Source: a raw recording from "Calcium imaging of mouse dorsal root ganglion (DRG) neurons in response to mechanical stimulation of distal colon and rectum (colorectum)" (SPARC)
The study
The authors remove mouse colorectum with its spinal nerves and T12 to S1 DRGs, keep them in 32–34°C Krebs solution, and image whole ganglia while stimulating the colorectum by distension, mucosal shear (20–30 ml/min) or chemicals, to characterise colorectal afferents and map where they lie.

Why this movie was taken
It is one of many recordings made to survey sensory neurons by ganglion and stimulus; nobody chose it for what it shows, so it may be uneventful. Live L1 DRG, female, 15.7 weeks, saline group; VGLUT2 neurons express GCaMP6f (brighter when calcium rises). Only a small share of neurons serve the colon. The stimulus, mucosal shear, is read from the file name; onset times are not recorded. Widefield. Top: fluorescence, reduced in size. Bottom: same field, aligned, each spot's rise over baseline relative to its surroundings (black none, white 4%), lightly smoothed; it hides field-wide changes, and focus shifts, movement or debris can light it up. Rings or crescents are probably dust. 175 frames, 0 to 34.8 s, one in 12 kept, so brief events can be missed. Scale not recorded; the record's frame rate and pixel size do not fit this file.

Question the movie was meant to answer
Does any neuron in this ganglion change its calcium signal during mucosal shear of the colorectum, and if so where and when?

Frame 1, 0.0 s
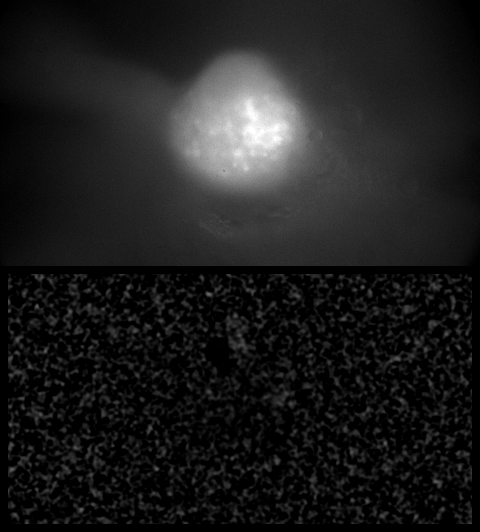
The L1 dorsal root ganglion holds the cell bodies of sensory neurons, each with one axon that splits toward the periphery and the spinal cord. A small minority of them supply the colorectum; in mice, lumbar colonic afferents are known to travel mainly in the splanchnic nerves, and only about 4% of mechanosensitive splanchnic colonic afferents are of the mucosal type (PMC6288476). When fluid shears the mucosa, such endings should depolarise and fire a brief burst. Spikes that reach the ganglion can invade the cell body and open voltage-gated calcium channels, so GCaMP6f in that VGLUT2 neuron should brighten quickly. In lumbosacral ganglia of this mouse type one spike usually adds more than 3%, and the signal returns to baseline in 1 to 2 s (PMC6513768). The experiment asks which cell bodies, if any, do this.

At the start, the ganglion appears to be at rest. Its neurons show as a crowded group of bright cell bodies within a domed mass, with a dim, out-of-focus band, probably nerve or root, leaving one side. Their steady brightness reflects indicator level, depth and resting calcium together, so the brightest cells are not necessarily active. The relative-change map shows no compact, cell-sized rise above the noise; a faint, broad patch beside a dark one over the upper dome looks more like something shifting locally in or above the tissue than firing. Whether shear has begun is unknown.

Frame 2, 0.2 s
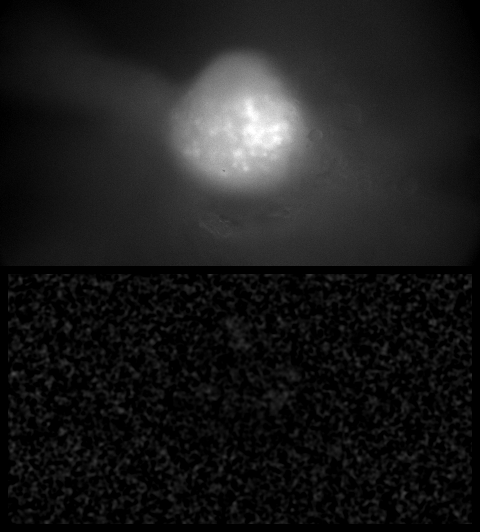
The ganglion's neurons stay at rest: over these 0.2 s no cell body in the bright cluster gains a compact calcium rise above the noise. GCaMP6f needs only tens of milliseconds to begin brightening after a spike burst, so a strongly firing VGLUT2 neuron in focus could have shown up by now. A single spike, or firing in a deep cell blurred by its neighbours, could still be missed.

The dark patch over the ganglion seen at the start has gone, and the broad, faint patch beside it has weakened. A dark area that fills in within 0.2 s, with no matching change in the cell bodies, fits a small shift or focus change, or something drifting across the light path, better than calcium being pumped out of neurons. This supports the earlier reading that the pair was not firing. Either shear has not begun, or it has not yet driven a detectable response here.

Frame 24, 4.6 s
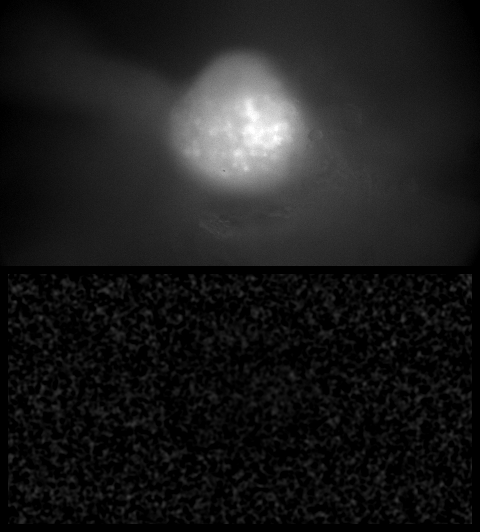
The ganglion's neurons remain at rest across these 4.4 s: no VGLUT2 cell body shows a compact calcium rise that stands clear of the noise and lasts, and the bright cluster keeps its pattern. Sustained firing in a shallow colonic afferent should hold its GCaMP6f signal up across several of these frames, so strong, prolonged firing in an in-focus cell is unlikely here. A weak or out-of-focus response could still be missed.

A broad patch near the blurred tip of the dome comes and goes. It lasts to about 1.8 s, gives way near 2.8 to 3.0 s to a brighter nerve-facing side, returns at 3.4 to 4.4 s with a dark partner, and is fading by 4.6 s. The brightest cells meanwhile stay faintly raised throughout, without following the tip, so the two are probably separate: the cells may reflect a slow drift in indicator brightness, the tip a local structure shifting in or above the tissue. The well-focused cell bodies, whose sharp edges should betray any rocking, show no such pairs, so the whole ganglion probably is not tilting. None of this shows whether shear has begun.

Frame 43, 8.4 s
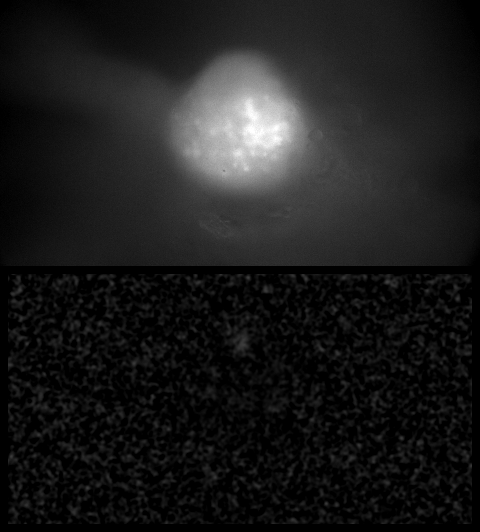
No in-focus VGLUT2 neuron shows a convincing calcium response, although the tissue is briefly jolted: at 5.2 s the ganglion and the debris beside it are displaced together, by about a third of a percent of the ganglion's width, and are almost back by 5.4 s. A shared jolt points to movement of the preparation or microscope, not to the neurons. The bright cell bodies keep their pattern, and none gains a compact rise that lasts.

The upper dome again brightens diffusely between its tip and the bright cluster: clearly at 5.4 to 5.6 s, just after the jolt, weakly at 6.4 to 6.6 s, and more strongly at 8.2 to 8.4 s. The patch spans several cell widths. The brightest cells stay faintly raised throughout, but not in step with it, so they do not show that the ganglion is tilting. At 8.4 s the patch has no obvious dark partner. A deep neuron firing short bursts, its GCaMP6f light scattered by overlying tissue, therefore remains possible, as does a structure shifting locally in or above the dome. Firing should return at the same spot, with a fade lasting a second or so and no changes elsewhere. Nothing yet links it to shear.

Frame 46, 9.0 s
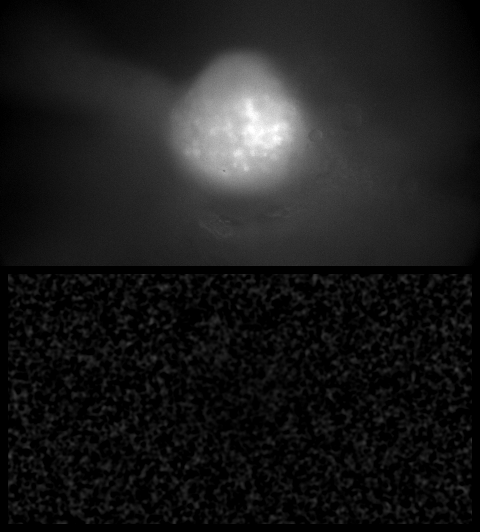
The ganglion's neurons show no sustained response, and the diffuse brightening in the upper dome ends. It is still strong at 8.6 s, looking slightly more compact than at 8.4 s, falls to about half by 8.8 s and is in the noise by 9.0 s. A faint trace appears on the lower flank away from the nerve as it fades. No in-focus VGLUT2 cell body gains a lasting rise.

Such a loss within about 0.4 s is faster than expected from a neuronal cell body, where calcium must be cleared and GCaMP6f must release it; in DRG neurons the signal usually takes 1 to 2 s to return to baseline (PMC6513768). That shifts the balance toward something moving locally in or above the dome. It does not exclude a deep neuron: the patch rose only about 0.6% above its surroundings, so partial decay could soon hide it, and its narrowing at 8.6 s fits a scattered point source as well as chance noise. A recurrence in the same place with a slower fade would favour firing. No link to shear can be drawn.

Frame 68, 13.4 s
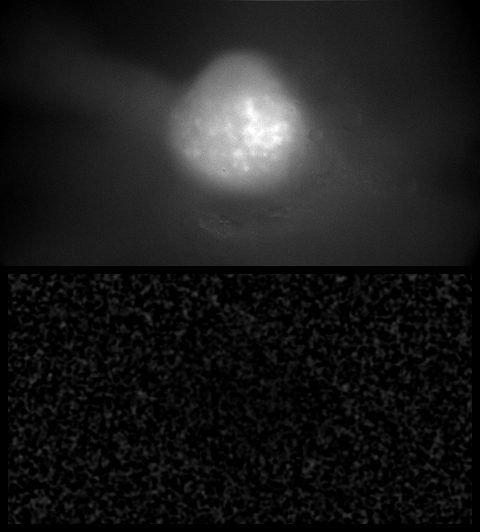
The ganglion's neurons stay quiet over these 4.4 s: the VGLUT2 cell bodies keep their pattern of brightness, and none shows a compact GCaMP6f rise that lasts from one sampled frame to the next. Steady firing is therefore unlikely in any well-focused cell here. That is a limited test for mucosal afferents, which are silent at rest and answer stroking with only a brief burst (PMC6288476), but even one burst should leave a signal for a second or so.

The upper dome changes again, with its pattern reversed. From 11.0 to 12.6 s, and most clearly at 11.6 s, the nerve-facing shoulder brightens while the area beneath the tip darkens; the pair is gone by 13.4 s. The earlier patch lay beneath the tip itself. A neuron should brighten at one fixed place without alternating with its neighbour, so a blurred structure moving back and forth in or above the dome is likelier. The neurons' silence could mean that shear has not begun, that few or no colonic afferents lie in the focal plane, or that those present are insensitive to it; the movie cannot yet separate these.

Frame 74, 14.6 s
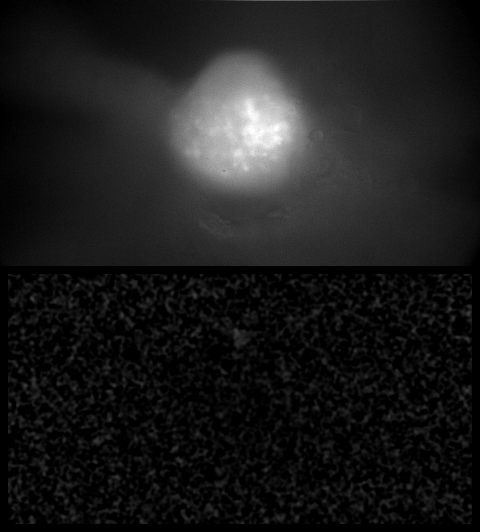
Something shifts locally in or above the ganglion's upper dome here; its neurons give no clear sign of firing. A patch as wide as a cluster of cells emerges beneath the tip at 14.0 s, peaks at 14.2 to 14.4 s at about 1% and weakens by 14.6 s. A dark area forms on its nerve-facing side and fades with it. Calcium entry into one neuron should brighten that cell without dimming only one side of its surroundings, whereas displacing a blurred bright or shadowing structure would produce such a pair, as at 0.0 and 3.8 s. Rocking of the whole ganglion is less likely, because the well-focused cell bodies, with sharper edges than the smooth dome, show no matching pairs.

This is the recurrence an earlier note said might favour a deep firing neuron, but the paired dark area and lack of a slow fade so far weigh against that. A deep response coinciding with movement remains possible. Meanwhile the in-focus VGLUT2 cell bodies keep their pattern, with no lasting GCaMP6f rise, so nothing yet points to a colonic afferent answering shear.

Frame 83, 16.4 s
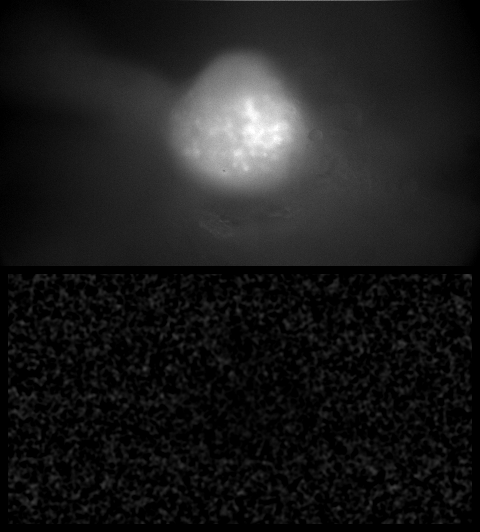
The ganglion returns to its quiet state. The patch in the upper dome is faint at 14.8 s and lost in the noise by 15.2 s, so from its peak at 14.2 to 14.4 s it faded over several tenths of a second. That is more gradual than the drop after 8.6 s and would be compatible with GCaMP6f decay in a deep neuron, which slightly softens the last note's point about the missing slow fade. A tissue shift relaxing over the same time would look alike, and the earlier dark partner still favours that.

A trace at the same spot at 15.8 to 16.0 s barely exceeds the background flicker and is gone by 16.4 s, so it does not count as a second response. The in-focus VGLUT2 cell bodies keep their pattern, with no compact, lasting calcium rise, so no neuron here can yet be called shear-responsive.

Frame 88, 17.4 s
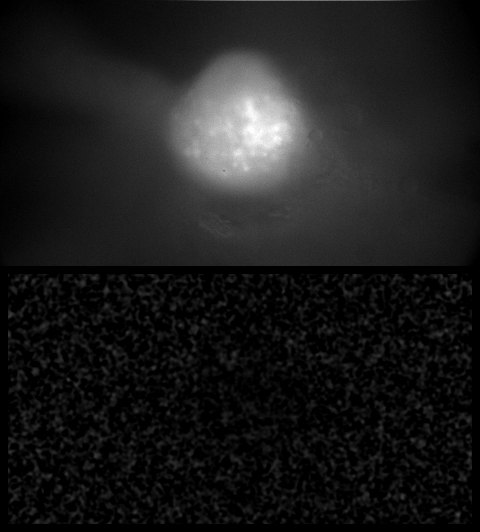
The ganglion's neurons stay quiet, while the structure in or above its upper dome probably shifts briefly once more at 17.2 s. There a small dark area appears beneath the tip, with a faint brightening beside it toward the nerve; both are absent at 17.0 s and lost in the noise by 17.4 s. The order is reversed from 14.2 to 14.4 s, when the dark area lay on the nerve-facing side. A blurred object displaced the opposite way would produce that swap, whereas a firing neuron should brighten at its own fixed place and fade more slowly. The dome's own brightness is too smooth for small movements of the ganglion to cause this, and the sharp cell bodies show no matching change, so material drifting or swinging over the tissue is at least as likely as movement of the tissue itself. The earlier fade after 14.4 s is not settled by this.

No in-focus VGLUT2 cell body gains a compact, lasting GCaMP6f rise, so there is still no sign of a colonic afferent answering shear.

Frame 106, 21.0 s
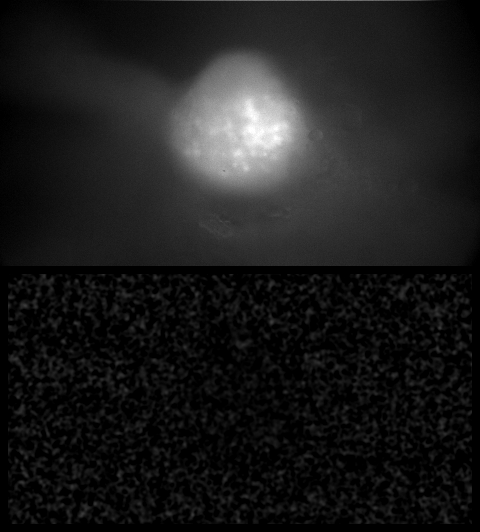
The dome's disturbance swings one way and back, while the ganglion's neurons stay quiet. A patch brightens below the tip at 17.6 s with a dark area on its nerve-facing side, is strongest at 17.8 to 18.0 s and is nearly gone by 18.6 s: the arrangement of 14.2 to 14.4 s and the reverse of 17.2 s. At 19.4 to 19.6 s it reverses again, with the nerve-facing shoulder bright, and a small spot lights up on the lower flank away from the nerve. Alternating sides fits a structure moving in or above the tissue better than a neuron firing at one fixed place. No heartbeat or breathing remains in this isolated preparation, so bath flow or contracting colorectal muscle tugging on the nerve are possible causes, though neither is visible.

No in-focus VGLUT2 cell body gains a lasting GCaMP6f rise up to 21.0 s. Sustained firing by a well-focused afferent is therefore unlikely. A burst would also be hard to miss between frames, since DRG signals take 1 to 2 s to decay (PMC6513768); weak or deep responses are what could escape.

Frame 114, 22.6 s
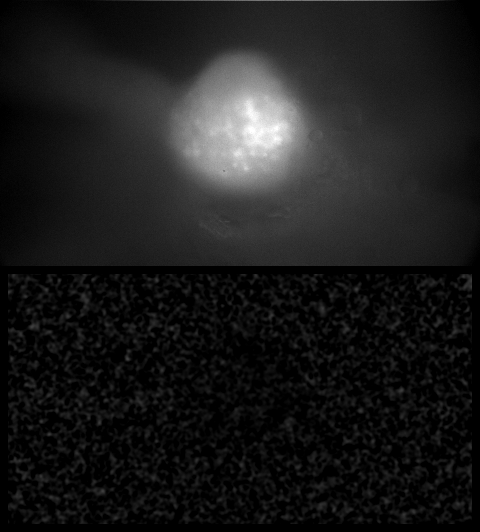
The L1 neurons give no established response over these 1.6 s, but one spot deserves watching. On the nerve-facing part of the cluster a compact, roughly cell-sized brightening of about half a percent appears at 21.2 to 21.4 s and then weakens. Its size would suit one VGLUT2 cell body, but it is far below the more than 3% that a spike usually adds in DRG neurons (PMC6513768), so it is at most a weak or out-of-focus signal and may be noise.

The upper dome changes again. A small patch beneath the tip stands above the noise at 22.0 to 22.2 s, with a darker area on its nerve-facing side, and is lost by 22.4 s: a weaker version of the arrangement at 14 and 18 s. A deep neuron's brief burst is less likely, because its calcium signal should not dim one neighbouring side. At 22.6 s, as that pair ends, a faint trace lies on the cluster's lower edge away from the nerve, in the same place as the flank spot at 19.4 s, when the dome had reversed. It therefore probably belongs to the same disturbance and not to a responding neuron.

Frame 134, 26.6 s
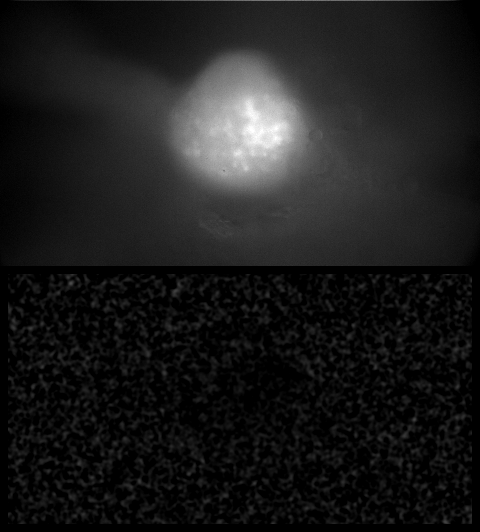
The L1 neurons stay quiet over these 4 s. The faint trace at the cluster's edge lasts to 22.8 s, fades by 23.2 s and returns weakly at 25.2 and 26.2 s. Each return comes when the nerve-facing side of the dome is the brighter one, so it probably belongs to the same disturbance and not to a firing neuron. The spot on the nerve-facing part of the cluster stays slightly raised through parts of this interval but never clearly. No VGLUT2 cell body gains a compact, lasting GCaMP6f rise, which again argues against sustained firing by a well-focused colonic afferent.

The dome keeps changing sides. A dark area near the tip has a weak brightening on the side away from the nerve at 23.2 s, but on the nerve-facing side at 23.6 to 24.0 and 25.2 s. By 26.6 s a dark wedge lies lower, on the shoulder away from the nerve, with a faint rim along the ganglion's border. These changes barely exceed the flicker, and their shifting sides suit something moving in or above the tissue better than calcium rising in one fixed neuron. They give no timing for shear.

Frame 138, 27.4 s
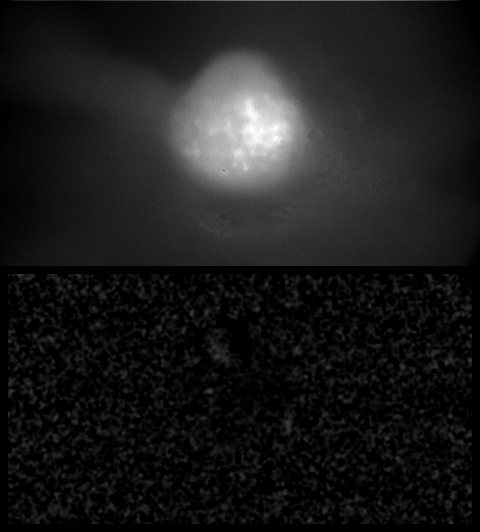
The whole preparation shifts at 27.2 s, so the small brightenings among the ganglion's neurons cannot yet be called responses. The ganglion and nearby debris move together by about a quarter of a percent of the ganglion's width and are still displaced at 27.4 s, which points to movement of the chamber or microscope more than to rotation of the ganglion. From 27.0 s a dark area forms beneath the tip, and by 27.2 to 27.4 s a broad patch stands beside it on the nerve-facing side, the arrangement seen at 17.2 s. A slender rise also appears on the lower flank away from the nerve, where traces were seen at 22.6, 25.2 and 26.2 s. Dome and flank again change as a set, so several neurons firing together is unlikely.

The better candidate for calcium entry is the compact, roughly cell-sized spot on the nerve-facing part of the cluster, the one seen at 21.4 s, faint at 27.0 s and slightly stronger by 27.4 s. A VGLUT2 neuron beginning to fire could look like this, but so could a bright cell body displaced by the shift. If it outlasts the dome pair and fades slowly, firing would be favoured; shear timing remains unknown.

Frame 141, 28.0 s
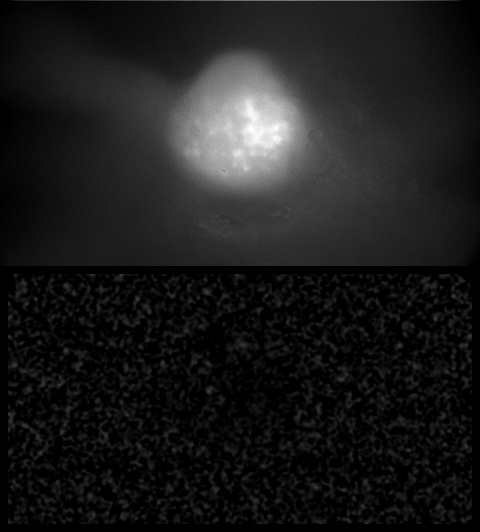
The candidate VGLUT2 neuron on the nerve-facing part of the cluster keeps its slight brightening after the shift has eased, but does not behave like a spiking cell. The dome pair weakens and the slender rise on the far flank is gone by 27.6 s, yet this cell-sized spot stays in place in every sampled frame to 28.0 s, strongest at 27.6 to 27.8 s and slightly weaker afterwards. It also persists when the dome pair is reversed at 27.8 to 28.0 s, darker on the nerve-facing side. Outlasting those changes passes the first half of the test set in the last note and speaks against one shared cause.

The local rise is only about 1.4% at its peak and builds over roughly 0.6 s. GCaMP6f in a DRG cell body usually jumps by more than 3% with one spike (PMC6513768), so an in-focus neuron firing a burst is unlikely; a weakly labelled or out-of-focus one, its signal diluted by surrounding light, could do this. The preparation has not fully returned to its former position, so a lasting local focus change also remains possible. Even if real, the firing could be spontaneous, since shear timing is unknown.

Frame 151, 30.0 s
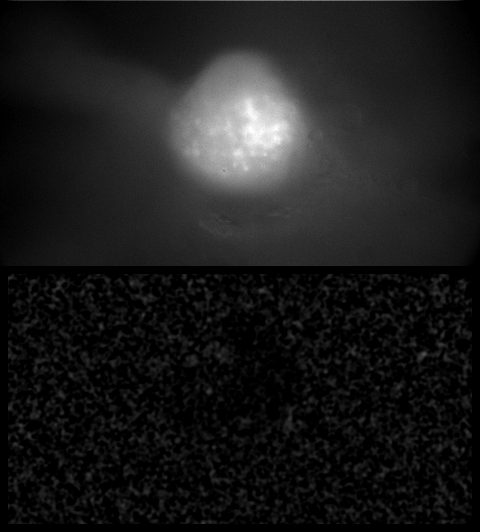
The candidate VGLUT2 neuron on the nerve-facing part of the cluster may be slightly raised a second time, again without a spike-like onset. Its cell-sized spot sinks into the flicker at 28.4 to 28.6 s, then returns at the same place at 29.0 to 29.2 s and again at 29.6 to 30.0 s, nearly as strong as before. Reappearing at one fixed place is unlike chance noise. It is also not the smooth decay of one short burst; low-rate or repeated firing would fit better, as would a small lasting change in focus, since the preparation is still slightly displaced.

The dome and flank pattern also returns by 30.0 s: the nerve-facing shoulder brightens broadly, the rest of the upper dome darkens, and the slender rise on the far lower flank reappears, as at 27.2 to 27.4 s. The spot does not simply follow it, having peaked just after the earlier pattern had passed and having returned at 29.0 s before this one formed. A single cause for both is therefore not established, but so small and slow a rise is weak evidence for firing. No other neuron responds convincingly.

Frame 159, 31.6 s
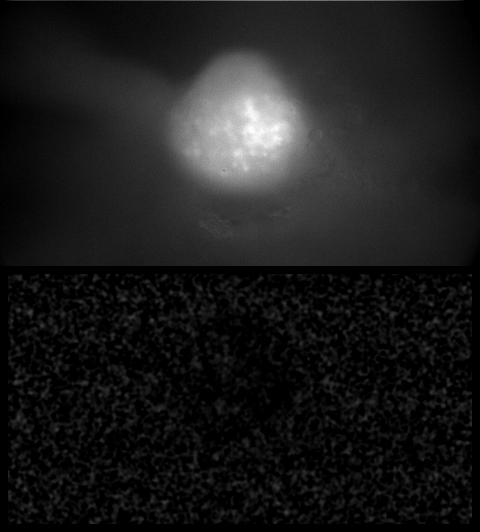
The candidate VGLUT2 neuron loses its slight calcium-like rise: its cell-sized spot weakens at 30.2 s, is lost by 30.4 to 30.6 s and does not return by 31.6 s. The broad brightening on the nerve-facing shoulder and the slender rise on the far flank are also lost within about the first half second. Fading together with those changes favours a shared cause, such as movement or focus, over firing. A signal this weak could still drop below the noise while GCaMP6f was decaying, so a brief low-rate burst is not excluded, but continued strong firing is unlikely.

The dark area over the cluster away from the nerve probably does not mean a sudden fall in calcium. Relative noise is lower where the ganglion is bright, and these brightest cells have also lost a few tenths of a percent against the rest of the ganglion, gradually since the start. So slow and shared a decline suits bleaching better than neurons being silenced. No other cell body gains a compact, lasting rise, so no shear response is established.

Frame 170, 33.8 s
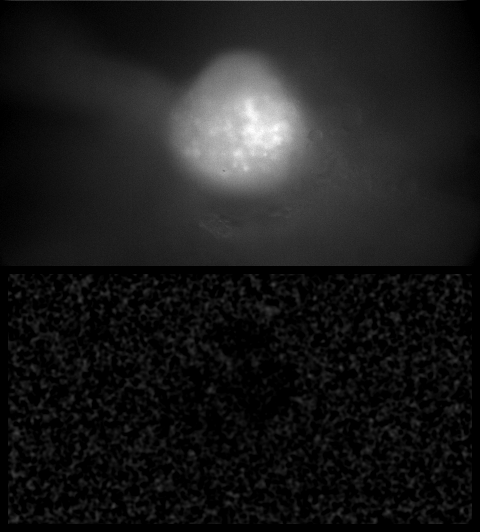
The L1 neurons stay quiet over these 2.2 s, and the candidate VGLUT2 neuron on the nerve-facing part of the cluster does not resume a clear calcium rise. A faint speck near its position at 33.8 s is no stronger than the surrounding flicker, so it does not count as renewed firing. Without a sustained return, the 27 to 30 s signal remains unconfirmed: weak firing is possible, but a small local focus change still explains it at least as well. No other in-focus cell body gains a compact, lasting GCaMP6f rise.

The disturbance over the dome is slight by 33.8 s, when a dark area lies beneath the tip with a weak brightening along the tip's border away from the nerve, and a fainter trace on the flank below. Both are close to the noise and lie at edges rather than over distinct cells, so they fit something moving in or above the tissue better than firing. Near the end of the recording, no response can be tied to shear.

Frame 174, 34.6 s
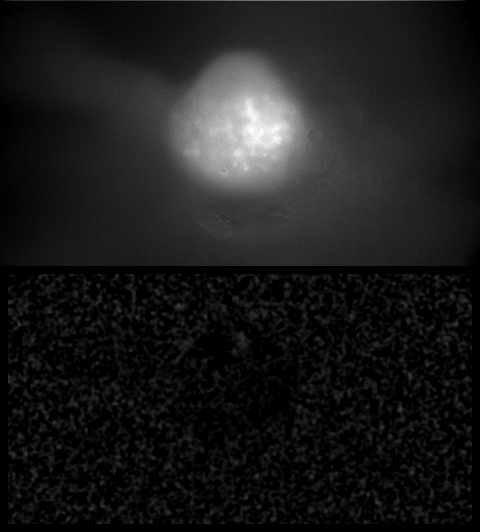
The L1 neurons end the recording as they began, with no established response to shear, while the disturbance over the upper dome probably returns once more. The dark area beneath the tip persists to 34.2 s and is nearly gone by 34.4 s. At 34.6 s a small patch brightens below the tip, with a dark area on its nerve-facing side and a faint streak along the border beyond. This is the arrangement seen at 14, 18 and 22 s. A deep VGLUT2 neuron starting to fire could brighten the patch, but would not explain the darkening beside it, and too little time remains to test for slow GCaMP6f decay.

The candidate neuron on the nerve-facing part of the cluster stays indistinguishable from flicker, so its weak signal, clearest at 27 to 30 s, remains the only possible, unconfirmed activity. Strong firing by well-focused neurons is unlikely, but weak or deep responses are not excluded. Without shear timing, this quiet cannot show that the ganglion lacks shear-sensitive colonic afferents.

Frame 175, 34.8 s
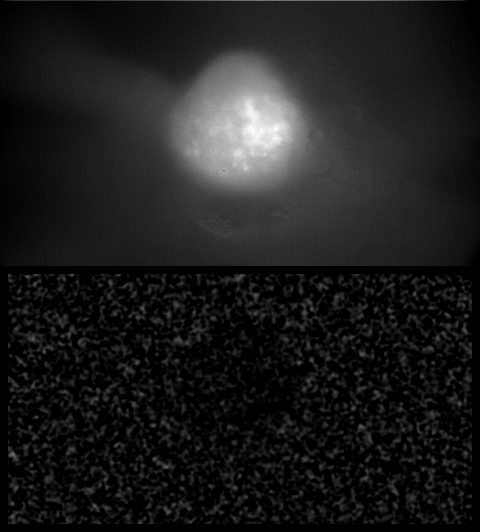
The L1 neurons end the recording without an established response to shear, and the dome's last disturbance is already over. The patch below the tip and its dark neighbour, both present at 34.6 s, are lost together by 34.8 s. GCaMP6f in a neuron that had just fired should fade more slowly and would not explain the dark side vanishing too, so something moving in or above the dome remains the likelier cause. The test is weak, because flicker rises across the whole field in this last frame, as it did in the first, probably because frames at the ends are averaged with fewer neighbours; it could hide a faint decaying signal.

No VGLUT2 cell body gains a compact calcium rise, and the candidate neuron on the nerve-facing part of the cluster stays silent. The movie's answer is therefore no confirmed responder, with one doubtful candidate, clearest at 27 to 30 s.

